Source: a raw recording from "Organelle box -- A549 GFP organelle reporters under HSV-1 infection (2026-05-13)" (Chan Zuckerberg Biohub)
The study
Live A549 human lung adenocarcinoma cells, each well carrying one GFP-tagged organelle marker, are left uninfected or given mCherry-tagged herpes simplex virus 1 (HSV-1) at MOI 3 and imaged on a spinning-disk confocal every 3 h. The collection pairs organelle reporters with label-free phase, viral and DNA signals.

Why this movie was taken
It is one of 16 fields of the infected LAMP1 well, B3; uninfected control fields come from another well, A3. Fields of one well may overlap and are not independent replicates. Top left: GFP-tagged LAMP1 (lysosome marker), maximum projection that may not span the whole cell depth. Top right: label-free phase, one plane. Bottom left: the virus's mCherry, which fills infected cells, one plane. Bottom right: Hoechst (DNA), one plane. Eight frames, at 0, 3, 6, 9, 12, 15, 18 and 21 h after virus was added; 0.352 µm per pixel. Fluorescence is reduced in size, shown at gamma 0.7 with fixed contrast, and may saturate. Bleaching, drift and focus are uncorrected. Cells can move, divide or detach unseen between frames.

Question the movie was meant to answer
Do the LAMP1 signal, cell shape, nuclei and viral mCherry change over 21 h after virus is added, and if so when and in which cells?

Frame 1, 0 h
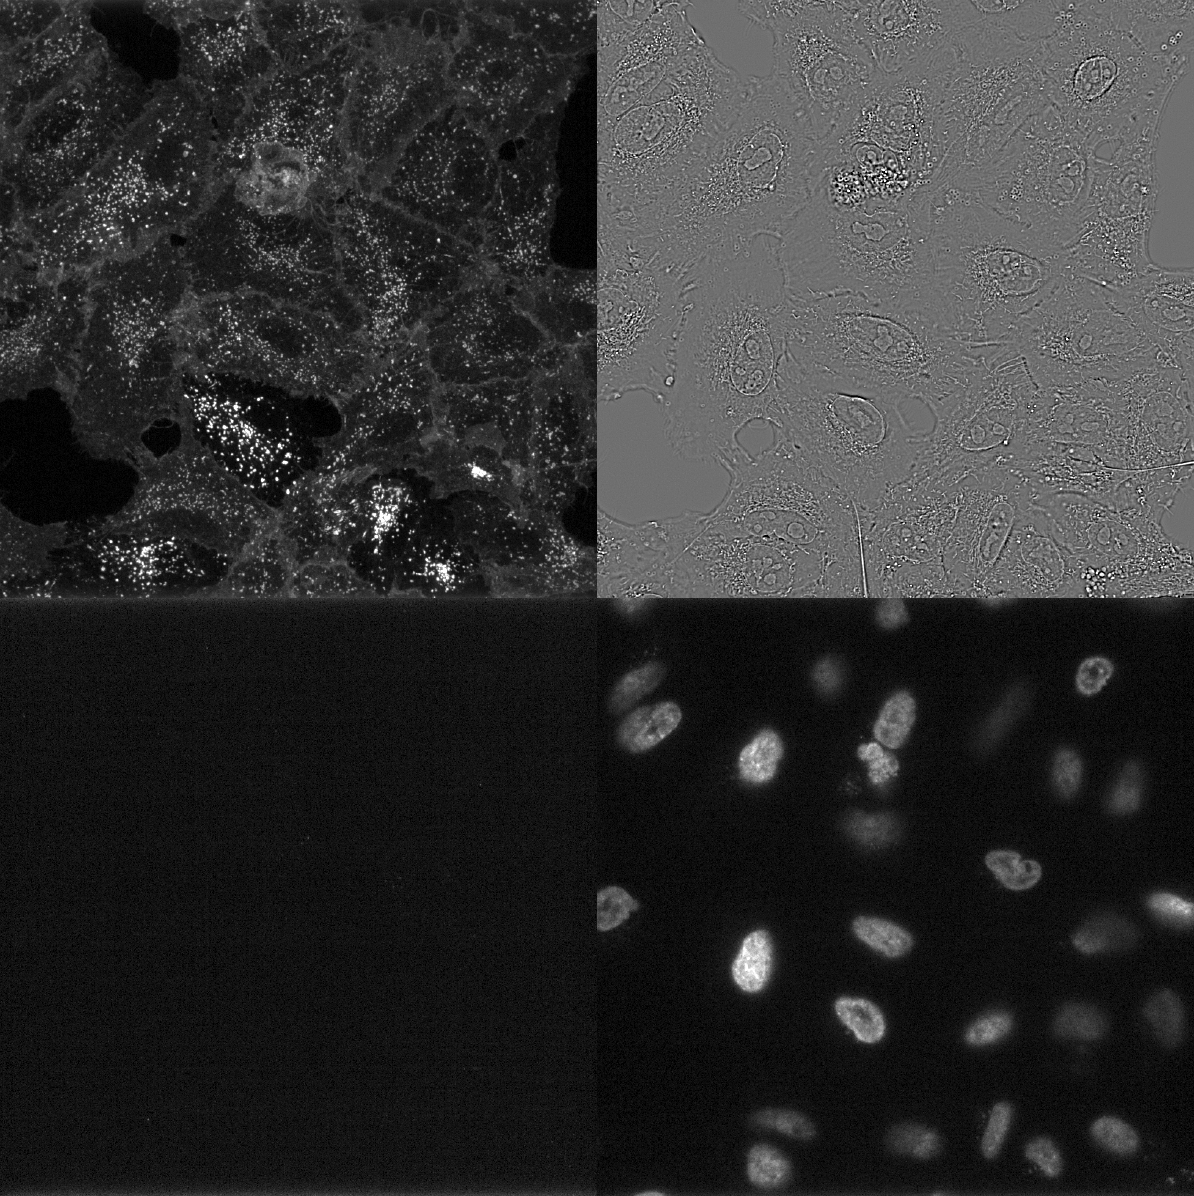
These A549 cells form a flat, nearly confluent epithelial sheet, and their lysosomes are reported by GFP-tagged LAMP1, a heavily glycosylated protein of the late endosome and lysosome membrane. Lysosomes normally receive endocytic and autophagic cargo and travel along microtubules between the cell centre and periphery. HSV-1 delivers its DNA to the nucleus, transcribes and replicates it there, and is known from other work to remodel chromatin, the cytoskeleton and the membranes it uses for envelopment. The series asks whether, and in which cells, lysosomes, shape and nuclei change as viral mCherry appears.

At 0 h no cell shows mCherry above background, as expected before viral gene expression. Most cells are spread and touching, with LAMP1 in many small puncta, often gathered around the nucleus, plus a faint haze and edge signal that probably reflects some LAMP1 at the plasma membrane. A few cells in the lower part of the field differ already, with larger, brighter puncta and almost no haze, perhaps from uneven reporter expression or trafficking. Most nuclei are smooth ovals with dark nucleolar areas; their uneven Hoechst brightness partly reflects the single focal plane. One granular cell with a lumpy, broken-up nucleus is probably dying, too early to blame on the virus.

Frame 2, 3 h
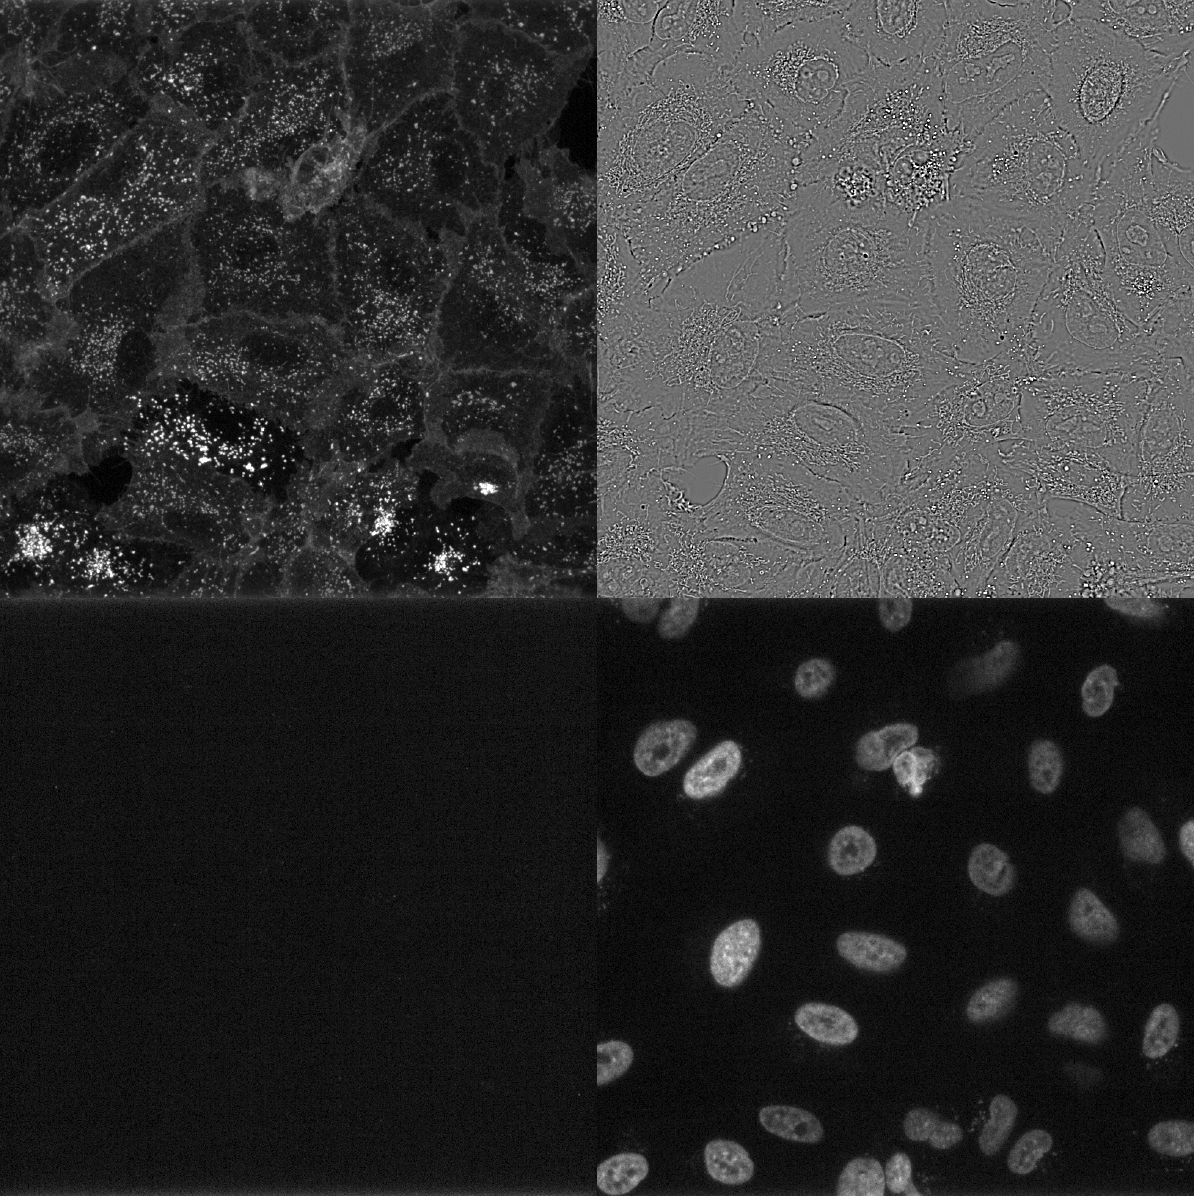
The cells are still behaving as a healthy, motile epithelial sheet: over these 3 h they spread and migrated into open substrate, so the large gap at the lower left has shrunk to a small hole and the one at the upper left has closed. Such closure usually relies on actin-driven lamellipodia at free edges. No cell shows mCherry above background. In other HSV-1 infections, entry and the first viral transcription can occur within this time, so the silence probably reflects reporter expression and maturation lag and does not prove that cells are uninfected.

LAMP1 remains in scattered, partly perinuclear puncta, with no shared redistribution. The bright, low-haze cells keep their phenotype, and another now lies at the lower-left edge, probably having migrated in, which supports a pre-existing difference in the reporter. Nuclei keep smooth outlines and nucleoli; their crisper chromatin is mostly better focus. The cell with the broken nucleus remains, its granular material now in two clumps, consistent with continuing death.

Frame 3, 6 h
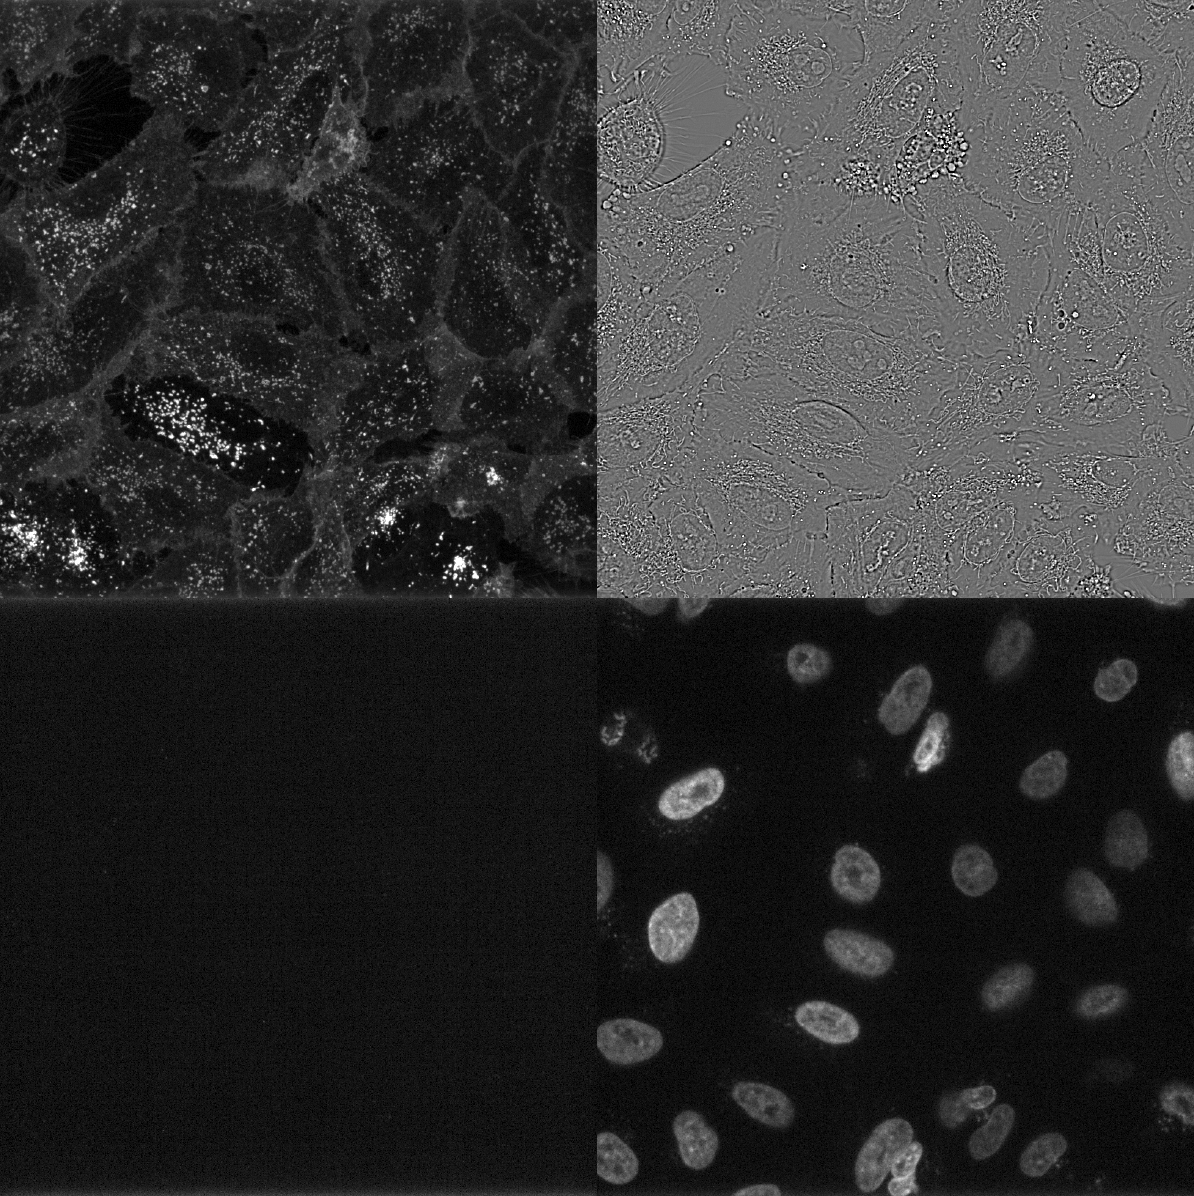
The sheet has stopped simply filling space: some cells are now pulling back from their neighbours, though still without viral mCherry. At the upper left one cell has rounded up, leaving thin retraction fibres across newly bared substrate, and its formerly oval nucleus is now two small groups of condensed chromatin pieces. Rounding on fibres with condensed chromosomes fits mitosis best, with the single plane perhaps cutting a chromosome ring or two separating sets; apoptosis or early viral damage remains possible. A cell at the lower-right edge also borders a new gap and has mottled chromatin, its cause unclear. Elsewhere the lower-left hole has closed, so migration continues.

LAMP1 shows no shared shift. The large bright low-haze cell keeps its puncta spread over about the same territory as before, and the two low-haze cells near the lower edge keep the tight clusters beside the nucleus that they have had since 0 h. The cell with the broken nucleus now has compact, bright chromatin and larger surrounding vesicles or blebs, supporting continued dying. Viral onset is not yet demonstrated.

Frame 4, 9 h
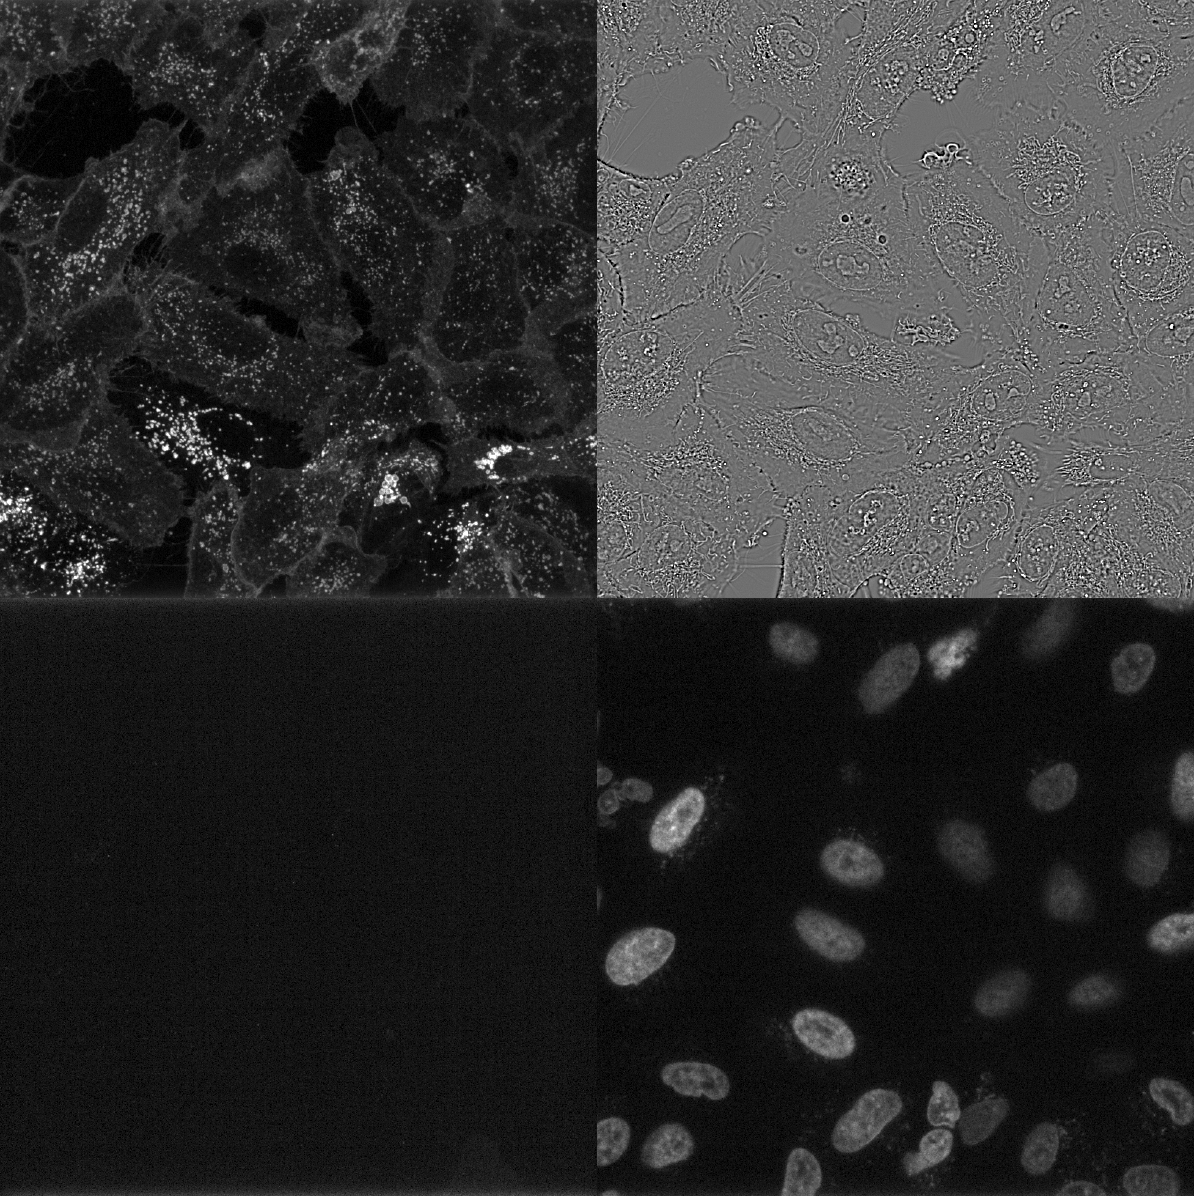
Viral gene expression is first detectable here: a faint but cell-shaped patch of mCherry now lies at the lower edge, clearly above the background of the rest of the field. The sheet is loosening further at the same time as cells shorten and pull away from their neighbours: the upper-left gap persists, another has opened at upper centre, and slits now separate cells mid-field. These cells show no mCherry. Early HSV-1 cytoskeletal effects could weaken adhesion, but migration and departure of the dying cell could also do this. That cell has moved up toward the top edge with an even lumpier nucleus, leaving vesicular debris behind.

Near the left edge, several small, smooth nuclear lobes now lie in a flattened cell. If this is the cell that rounded at 6 h, it probably left mitosis abnormally, with its chromosomes split among several nuclei, which makes apoptosis less likely.

LAMP1 changes little. The large low-haze cell keeps its puncta beside the nucleus with almost the same spread, and the narrow cell at the lower right has strongly clumped LAMP1 where a smaller clump already lay at 0 h; most others keep scattered puncta. Most nuclei remain oval, without clear viral chromatin remodelling.

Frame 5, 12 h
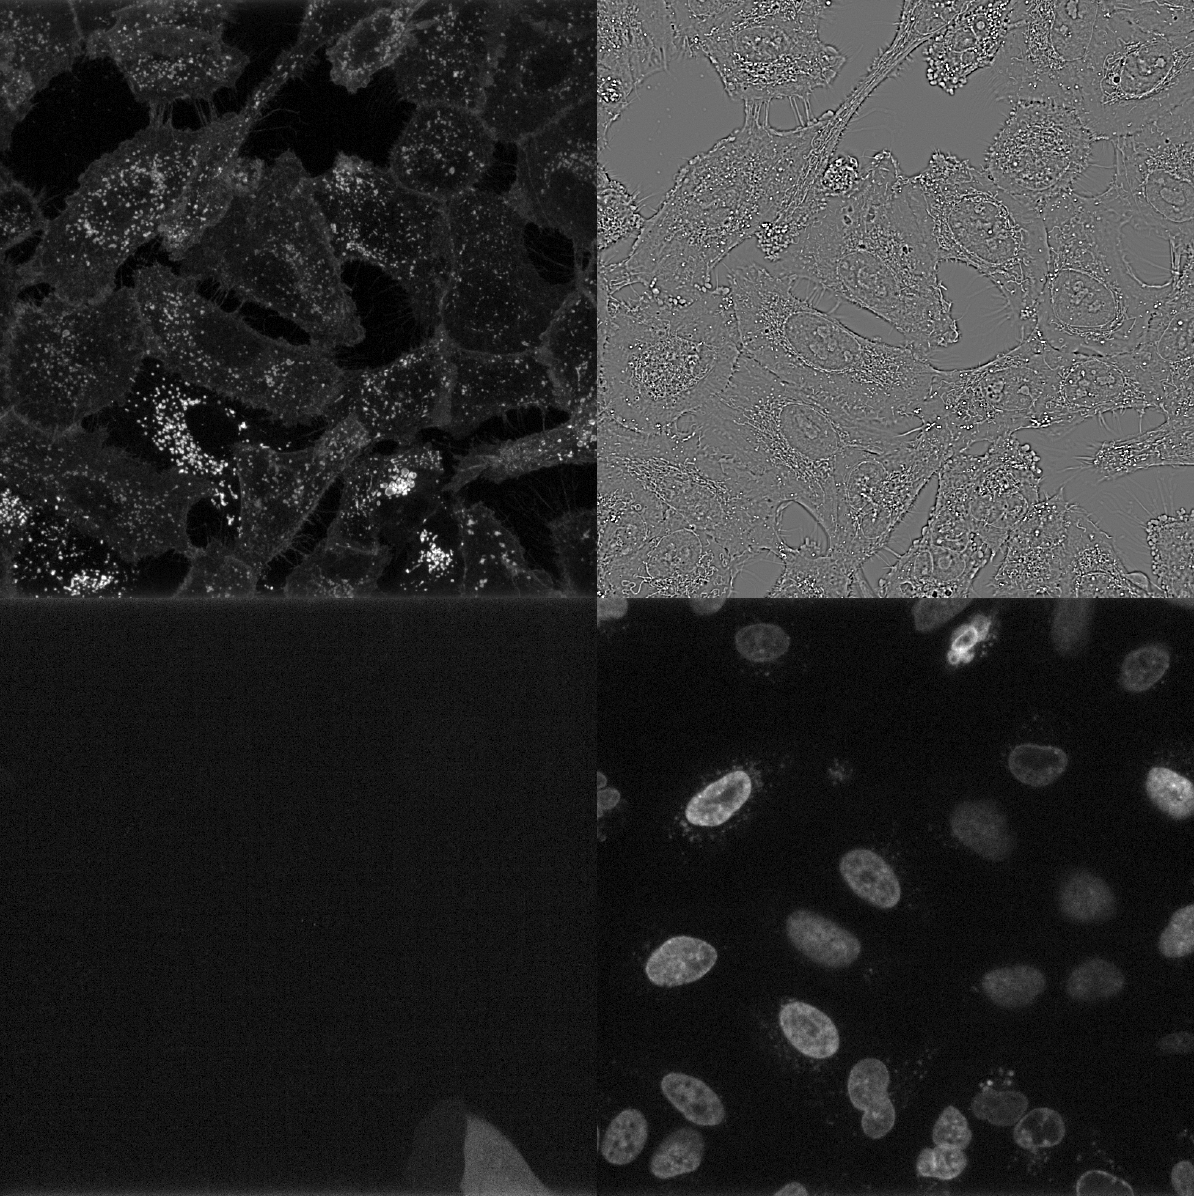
Viral gene expression is now established in this field: two adjacent cells at the lower edge contain mCherry, one strongly and one faintly, from the patch first seen at 9 h. Their nuclei have lost their even chromatin, leaving a bright Hoechst rim around a darker interior. In HSV-1 infection, expanding replication compartments displace host chromatin to the nuclear periphery [PMC6832731], so this probably marks active viral DNA replication. A rounded cell at the upper right shows a similar rim together with a very faint, cell-wide mCherry haze just above background, so its nuclear change and its reporter become detectable in the same interval. A trace of mCherry also appears at the left edge.

LAMP1 does not report this onset. The tight cluster beside the nucleus of the faintly positive cell has been there since 0 h with almost unchanged spread, as has the cluster in its mCherry-negative neighbour, while the brighter cell keeps scattered puncta. Clustering in these cells is therefore a pre-existing trait rather than a response to viral expression.

Many cells without mCherry are also retracting, widening gaps spanned by thin fibres; early infection is plausible but unproven. The dying cell's chromatin has condensed into bright rings and fragments.

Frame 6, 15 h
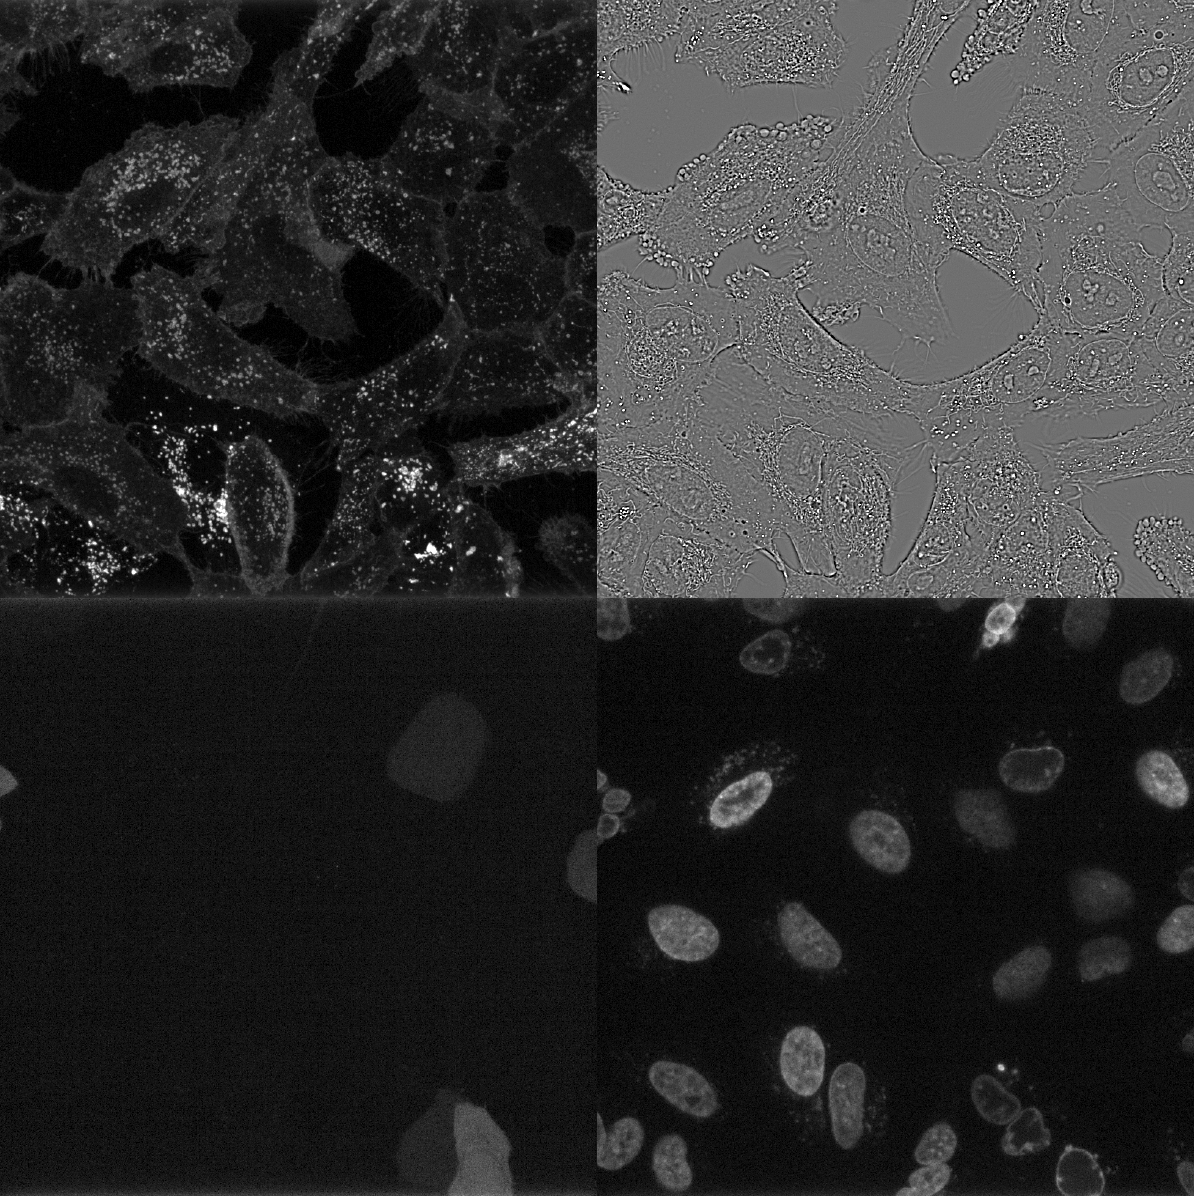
Infection is now visible in more cells. The upper-right cell with a marginal Hoechst rim brightens about ninefold in mCherry, turning the trace at 12 h into clear expression. The left-edge signal strengthens into a bright sliver, probably a cell lying mostly outside the field, a new positive cell appears at the right edge, and a faint haze now fills a cell at the top-left corner. Near the top left but deeper in the field, a nucleus that was nearly evenly stained at 12 h now has a rim and dim interior but no mCherry, so it is probably another infected cell. The nucleus of the fainter lower positive cell has become indented and lobed.

Lysosomes start to change in some of these cells. The upper-right positive cell has fewer LAMP1 puncta than at 9 h, and the long-standing cluster in the fainter lower cell begins to break into coarse clumps. A clustered mCherry-negative neighbour, whose nucleus also now looks rimmed, has loosened slightly, within its earlier range.

Retraction continues and the mid-field gap enlarges. Several margins, some mCherry-negative, now carry blebs, probably where the membrane detaches from a contracting actin cortex; infection and general stress both remain possible. The heavily blebbed cell at the top edge is the one that has been dying since 0 h.

